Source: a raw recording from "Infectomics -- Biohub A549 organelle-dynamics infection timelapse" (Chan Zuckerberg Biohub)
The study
The archive collects 3D timelapses of live A549 human lung adenocarcinoma cells carrying fluorescent reporters, uninfected or infected with a flavivirus, filmed on a combined label-free and light-sheet microscope. With this marker, 9 uninfected fields (well A2) and 45 dengue virus fields (MOI 5, five other wells) were filmed.

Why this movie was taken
It is one uninfected control field from well A2, with no virus or vehicle added, for comparison with the dengue wells. Left panel: fluorescence, green = SEC61B (endoplasmic reticulum), magenta = pAL40 (viral infection reporter). From general knowledge, not the record, such reporters are anchored in the endoplasmic reticulum and move into the nucleus when cut by the viral protease. Right panel: label-free phase of the same field, one plane. 67 frames, 30 min apart, from 3 h to 36 h after the other wells were infected; 0.227 µm per pixel. Fluorescence is a projection that may not span the cells' whole depth, shown with gamma 0.7 and fixed contrast; the brightest parts can saturate. Bleaching, drift and focus are not corrected. Fields of one well can overlap. The recording was not chosen for what it shows.

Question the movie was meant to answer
Without virus, how do the cells, their endoplasmic reticulum marker and the infection reporter look and behave over this period?

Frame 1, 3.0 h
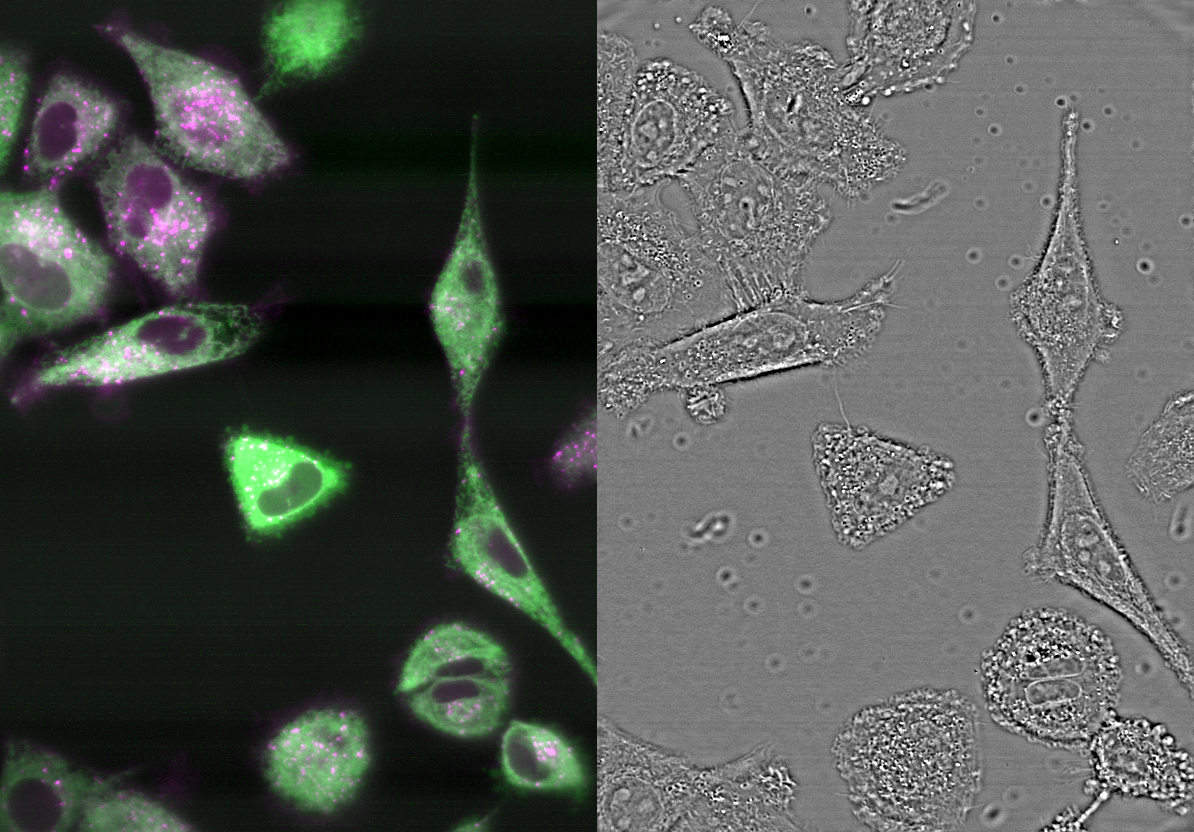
These A549 cells are spread, interphase lung carcinoma cells, each with one continuous ER system of nuclear envelope, dense perinuclear ER and peripheral tubules. SEC61B, a tail-anchored subunit of the Sec61 translocon, which inserts new proteins into or across the ER membrane, marks this system. It rims the nuclei and resolves into an open tubular net in the thin end of the elongated cell beside the cluster. Its level varies widely, and the triangular cell is by far the brightest, probably reflecting reporter expression rather than a different ER state.

The pAL40 reporter should stay outside the nucleus unless viral protease releases it. Without virus, this field tests how stable that baseline is while cells move, divide or die. The reporter now lies in cytoplasmic puncta and diffuse signal; the puncta may be lysosomes or aggregates, but no marker identifies them. Several nuclei in the cluster carry a faint, even reporter signal, which could be uncleaved leakage or light from above and below. Infection cannot explain it here, so weak nuclear signal alone is not evidence of protease activity.

The culture is sparse. Two spindle-shaped cells touch tip to tip, and a rounded pair of flattened, facing nuclei, separated by SEC61B signal, probably represents recently divided daughters.

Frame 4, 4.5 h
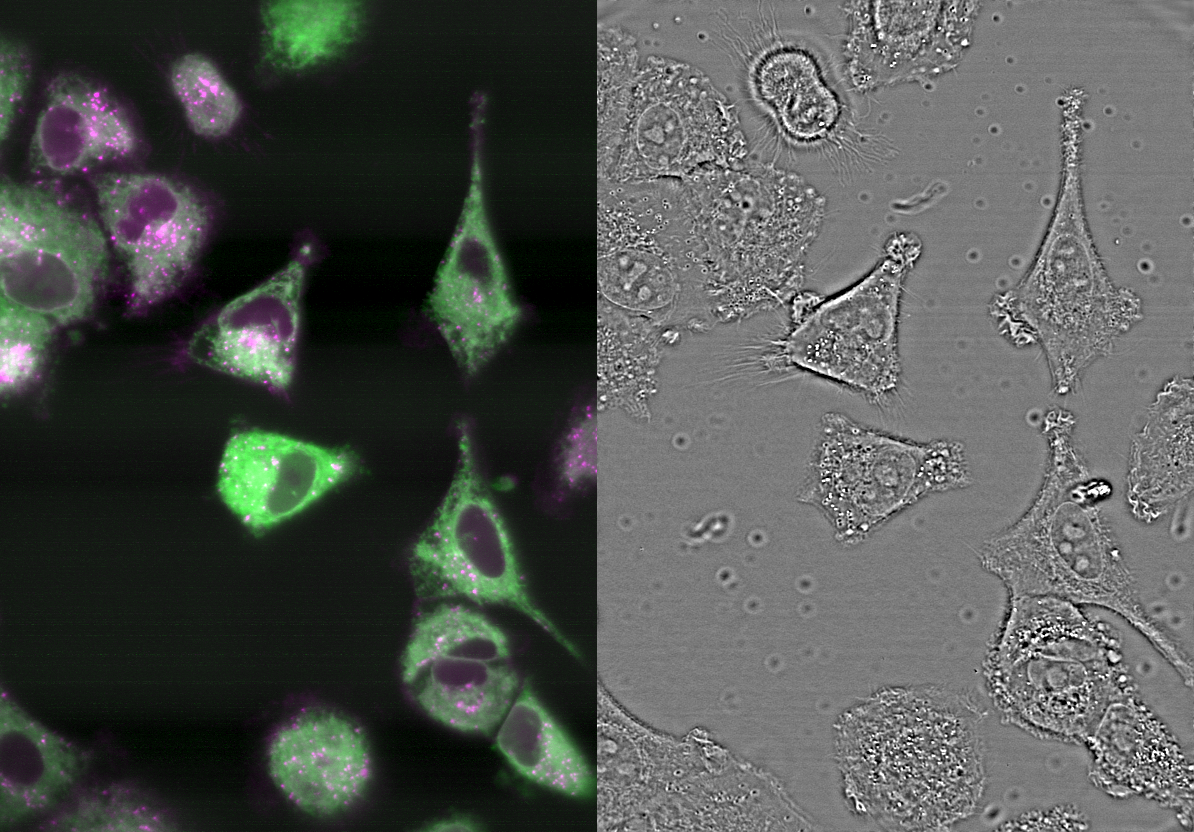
Motility dominates this interval. The elongated cell pulls its tail out of the cluster, leaving retraction fibres, and becomes compact by 4 h before extending a new ruffling tip. Actomyosin contraction probably drives the retraction. Its dense ER and puncta gather on one side of the nucleus, while an open SEC61B net still fills the thinner margins.

The spindle-shaped cells also part: their bridge thins to a strand by 4 h and is gone by 4.5 h. This could be a broken migratory contact or late separation of sisters.

In the upper cluster, one cell enters and probably nears the end of mitosis. It is spread at 3.5 h, narrows at 4 h, and by 4.5 h is a small body ringed by retraction fibres, with a waist between two still-joined halves. This fits a cleavage furrow, though the chromosomes are unlabelled and the rounded stage before it fell between frames.

pAL40 faintly fills ruffles and fibres beyond the SEC61B net, so some reporter is probably cytosolic or at the plasma membrane rather than in the ER. Its weak nuclear signal shows no sustained rise.

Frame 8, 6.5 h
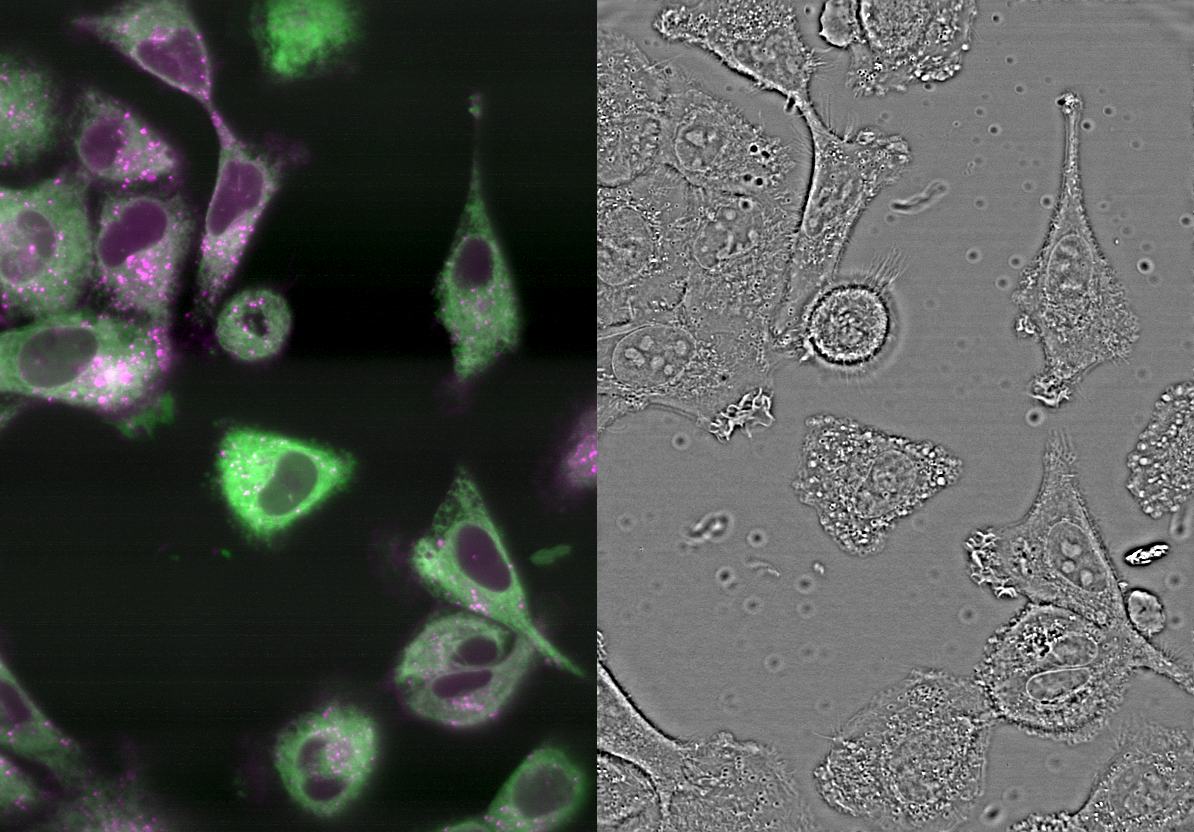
The cleaving cell finishes its division: by 5 h two small cells lie on either side of its former position. The sisters respread, and each shows a clear nucleus by 5.5 h. From 6 h a thin neck containing SEC61B and pAL40 signal links them as they pull apart, so abscission is probably incomplete, although renewed contact could look similar. Their nuclei carry weak pAL40 signal like their neighbours', perhaps from diffusible reporter enclosed as the nuclear envelopes reformed.

The motile cell stretches until 5.5 h, then collapses to a sphere with retraction fibres by 6.5 h. SEC61B forms a ring around an irregular, ER-poor centre without a smooth nuclear rim, as expected when mitotic ER is kept away from chromosomes and spindle. This is probably early mitosis.

The facing nuclei still share one rounded outline, so a binucleate cell is as plausible as separate daughters.

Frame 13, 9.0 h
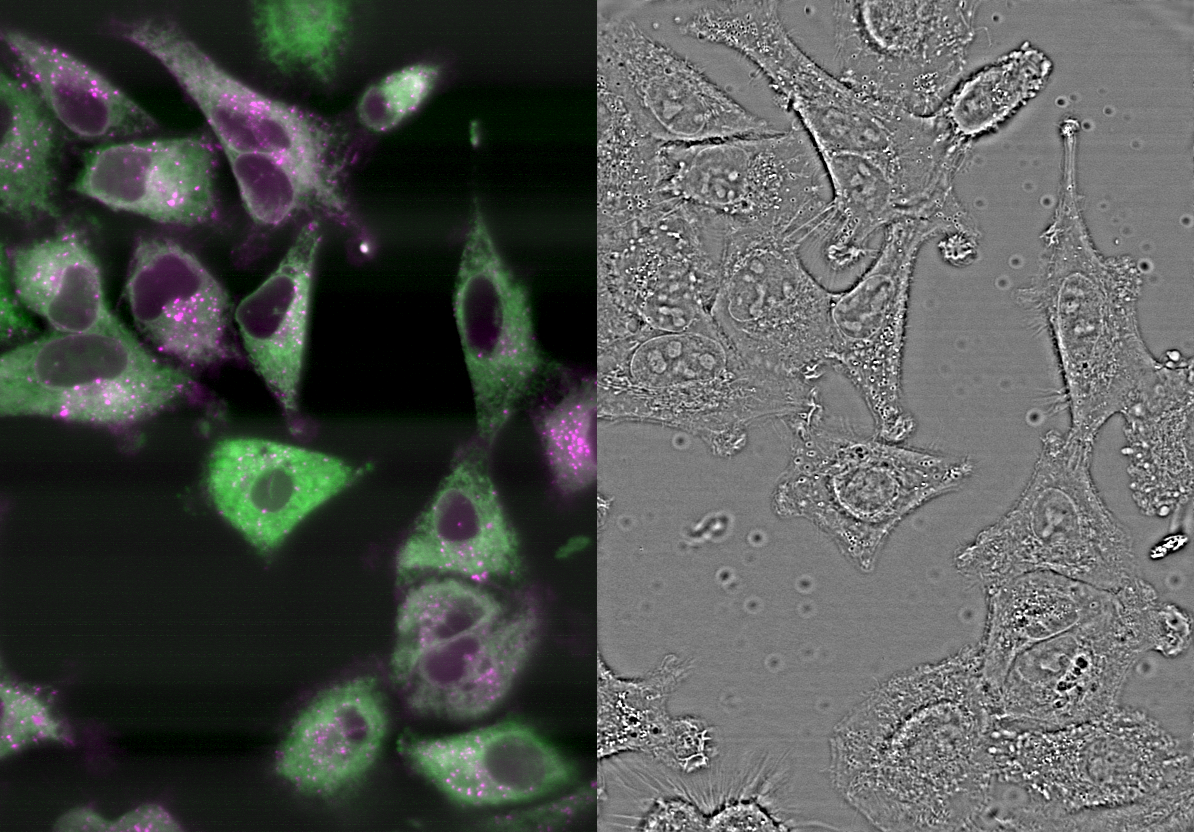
Cell division dominates this interval, confirming that the sphere was mitotic. It becomes two daughters by 7 h. One moves away as a compact, elongated cell, while the other respreads and rebuilds a smooth SEC61B nuclear rim. A neighbour on the cluster's far side is flat at 6.5 h, rounded with an ER-poor centre at 7 h, and split by 7.5 h, so rounding to cleavage takes about an hour. At the lower edge a third cell, flat at 8.5 h, is deeply cleft on retraction fibres by 9 h. Daughters of the first two divisions carry pAL40 puncta, and weak pAL40 signal returns to their nuclei without virus, supporting enclosure or leakage rather than cleavage.

The earlier necked sisters draw back together. Their nuclei abut by 7.5 h across a border visible in both phase and SEC61B, and by 9 h they lie within a nearly common outline. Close overlap or failed abscission could explain this.

The parted spindle-shaped cells touch again by 7 h and stay joined, which favours migratory contact over late separation of sisters. Between the facing nuclei, an oblique border now shows in phase, making two abutting cells likelier than one binucleate cell.

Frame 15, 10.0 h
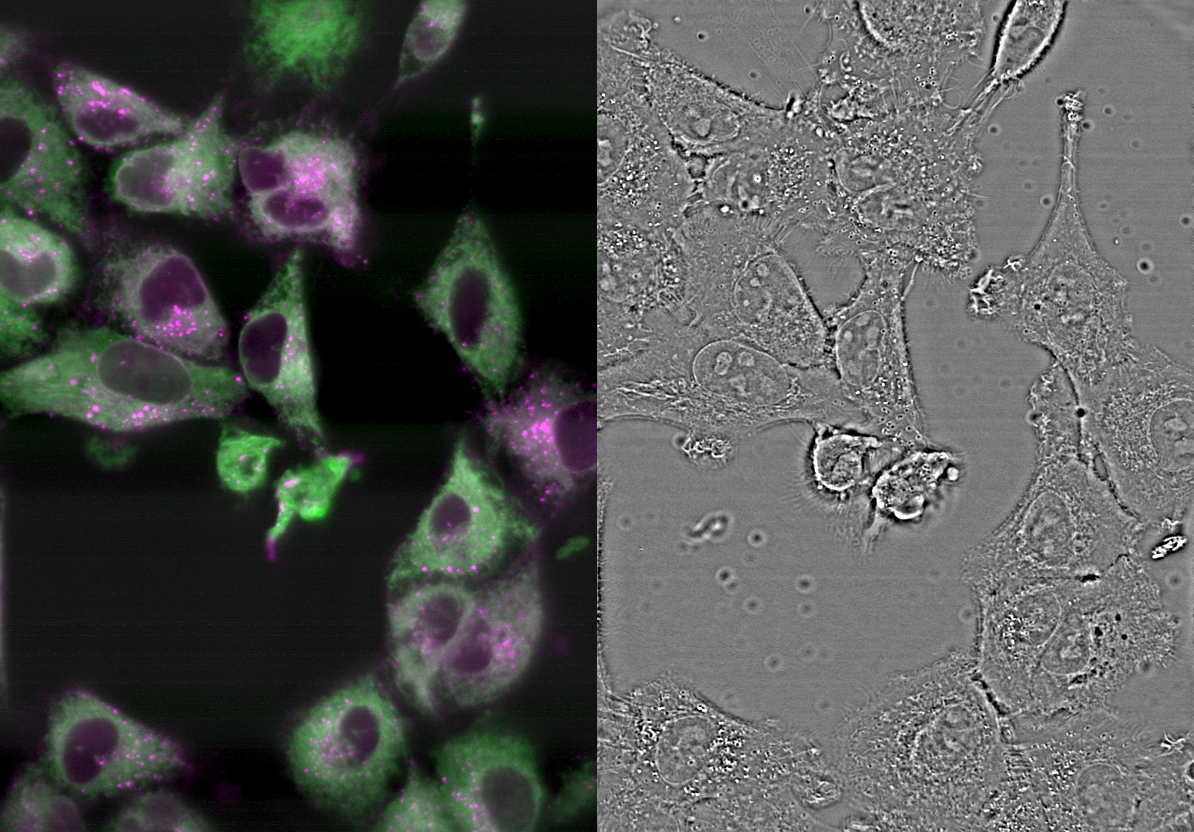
The brightest SEC61B cell now divides. At 9 h it is still spread, with an intact nuclear envelope crossed by a fold. By 9.5 h it is a sphere whose ER surrounds an irregular centre without a smooth rim, and by 10 h two small daughters lie side by side. Flat cell to separated bodies again takes about an hour. Both daughters remain unusually bright and carry pAL40 puncta, so division partitions ER and puncta between them. The shared brightness supports a cell-specific reporter expression level. One daughter already sends out pAL40-rich tips beyond its ER, probably beginning to respread.

The earlier necked sisters contract into one compact outline. A SEC61B-lined border, also visible in phase, still runs between the two nuclei, but the ER beside them looks continuous and their pAL40 puncta gather there next to both. This makes failed abscission more plausible, though tight overlap remains possible. A shared microtubule-organizing centre could gather puncta this way. A SEC61B-lined seam also separates the facing nuclei, strengthening the two-cell reading there. Nuclear pAL40 stays weak elsewhere.

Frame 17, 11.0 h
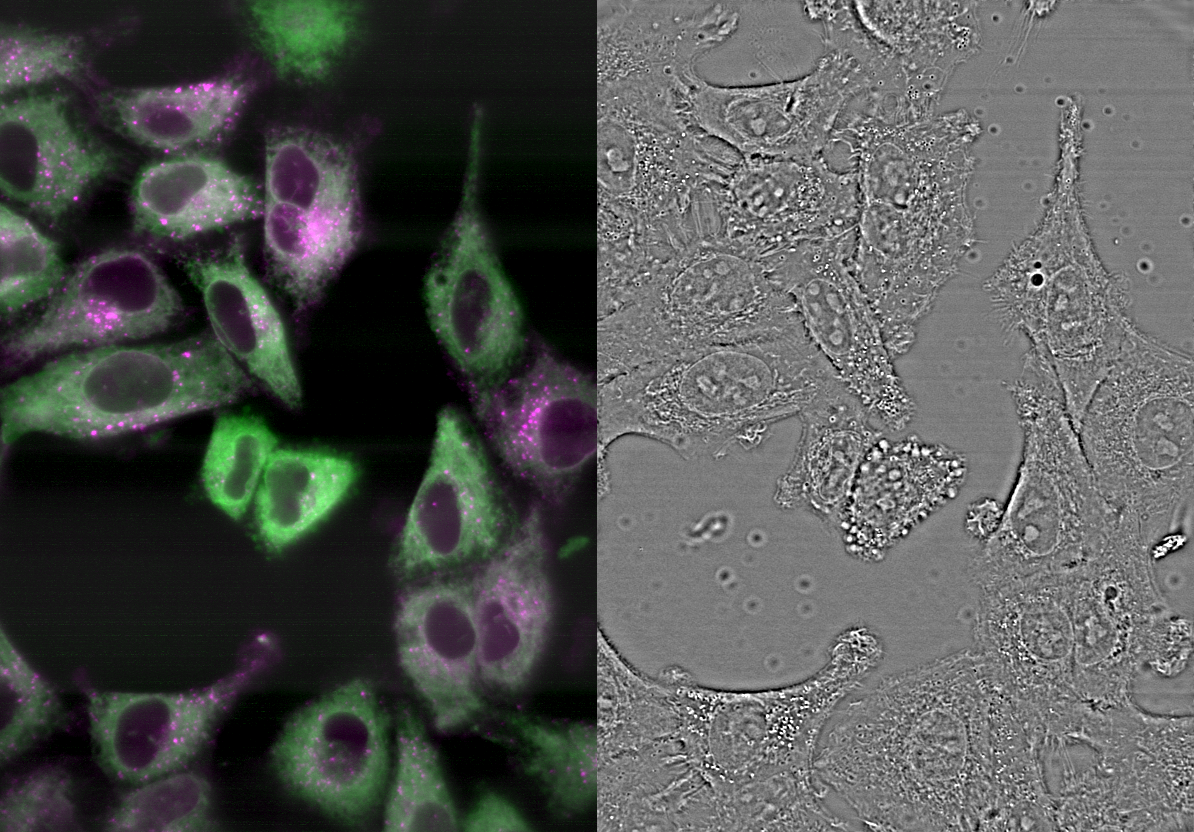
The bright daughters leave mitosis quickly. By 10.5 h both have spread and rebuilt smooth SEC61B envelopes around elongated nuclei lying roughly parallel across the division plane, and they stay abutted at 11 h. One keeps a beaded margin in phase, probably cortical blebs, as membrane and actin cortex readjust during respreading. Their nuclei show little pAL40 signal, so envelope re-formation alone need not make it conspicuous.

The sisters that drew back together now elongate as one body, with both nuclei along one side and pAL40 puncta converging into a single cluster beside them. This strengthens failed abscission. Conversely, the facing nuclei now sit in visibly distinct cells with different pAL40 levels.

Migration continues: a wedge-shaped cell retracts its tail, then extends another, and a lower cell sends out a ruffled, pAL40-rich, SEC61B-poor tip. In the long-tailed cell, an ER-excluding vacuole appears where a ruffle stood earlier, possibly a macropinosome.

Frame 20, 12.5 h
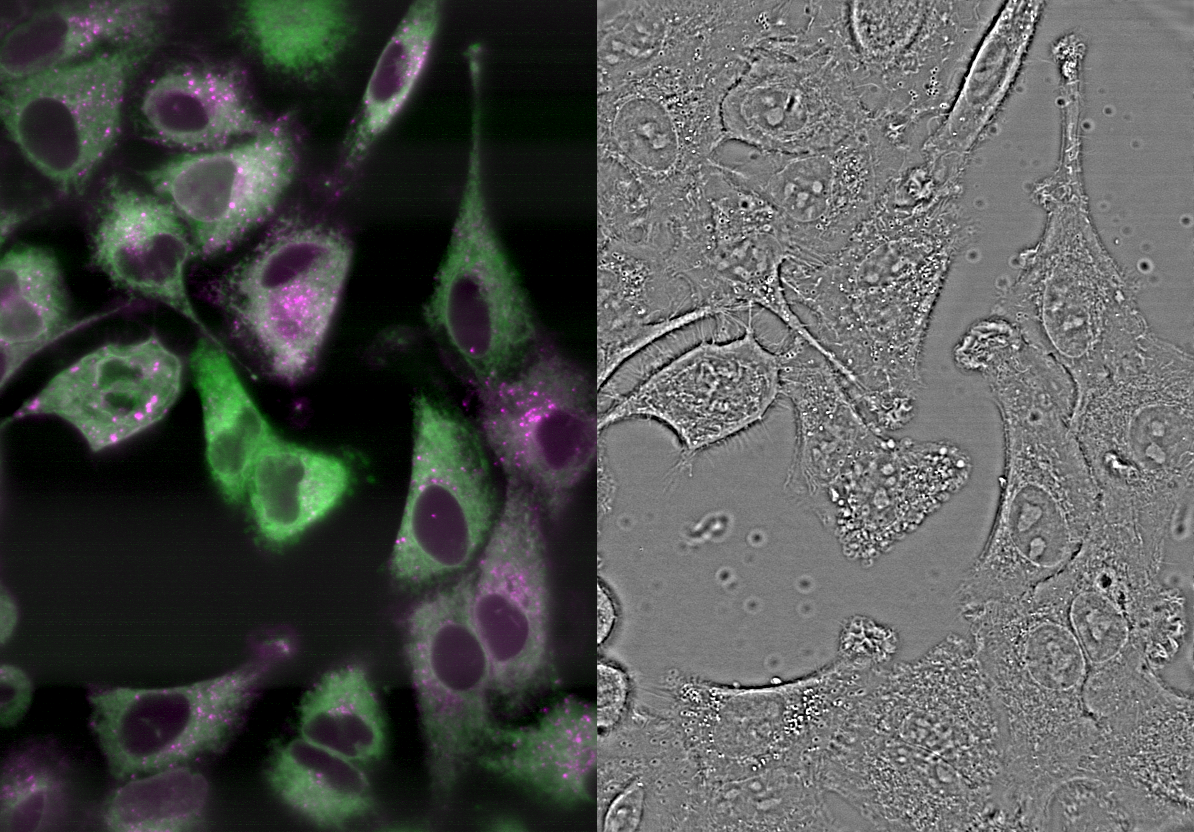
Three more cells divide or near division. A flat cell at the lower edge has lost its SEC61B nuclear rim by 11.5 h, is two separated bodies by 12 h, and by 12.5 h is two abutting daughters with rebuilt envelopes around folded nuclei, repeating the timing seen before. At another edge of the field, a cell rounds at 12 h and is two bodies at 12.5 h. The large cell beside the bright daughters shortens. Its nucleus, lobed but still rimmed at 12 h, is replaced by 12.5 h by two ER-poor spaces separated by SEC61B sheets, with enlarged pAL40 puncta near the margin. It is therefore probably in mitosis past envelope breakdown, perhaps with chromosome masses already separating, without having fully rounded.

In the presumed failed-abscission cell, the puncta cluster now lies over the second nucleus within one shared ER net, still favouring binucleation. A neighbouring spindle cell withdraws toward the cluster, trailing a thin tail, while its nucleus becomes deeply indented.

The ER-excluding vacuole is gone by 11.5 h, fitting a transient macropinosome. The bright daughter's beaded margin persists, so brief post-mitotic blebbing alone explains it less well. Nuclear pAL40 stays weak.

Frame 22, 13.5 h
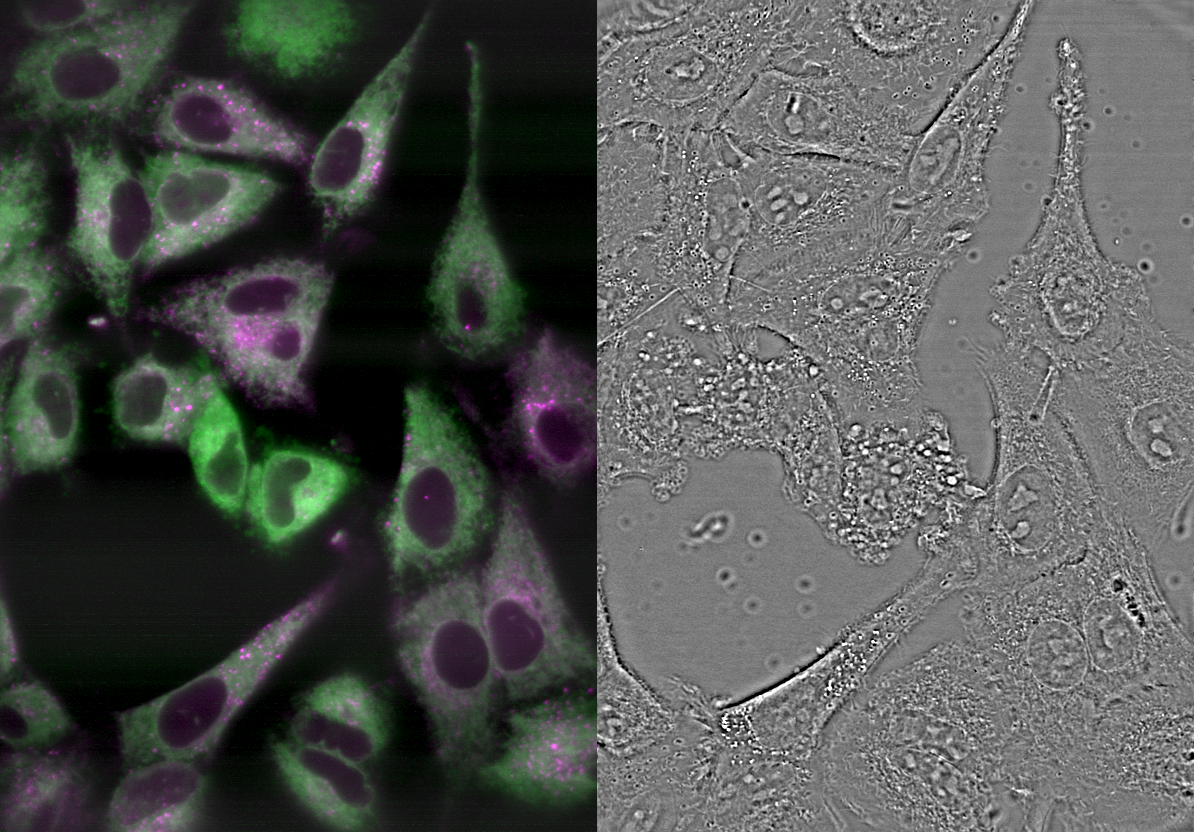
The lobed cell completes division without passing through a full sphere in the sampled frames. By 13 h it is two compact bodies joined by a narrow bridge, and by 13.5 h both daughters have flattened and rebuilt SEC61B envelopes around their nuclei. The enlarged pAL40 puncta go mostly to one daughter, so partition need not be equal, and neither nucleus becomes conspicuously pAL40-rich.

Nearby, the spindle cell withdraws its tail by 13 h and its indented nucleus becomes smooth and bean-shaped, probably as mechanical load on it eases. The lower ruffling cell stretches into a long process that reaches its neighbours by 13.5 h, with retraction fibres at its rear.

The presumed binucleate cell keeps one ER net, both nuclei and its pAL40 cluster. The bright daughter remains studded with refractile bodies, and small SEC61B-bearing protrusions at its margin suggest that some blebs contain ER.

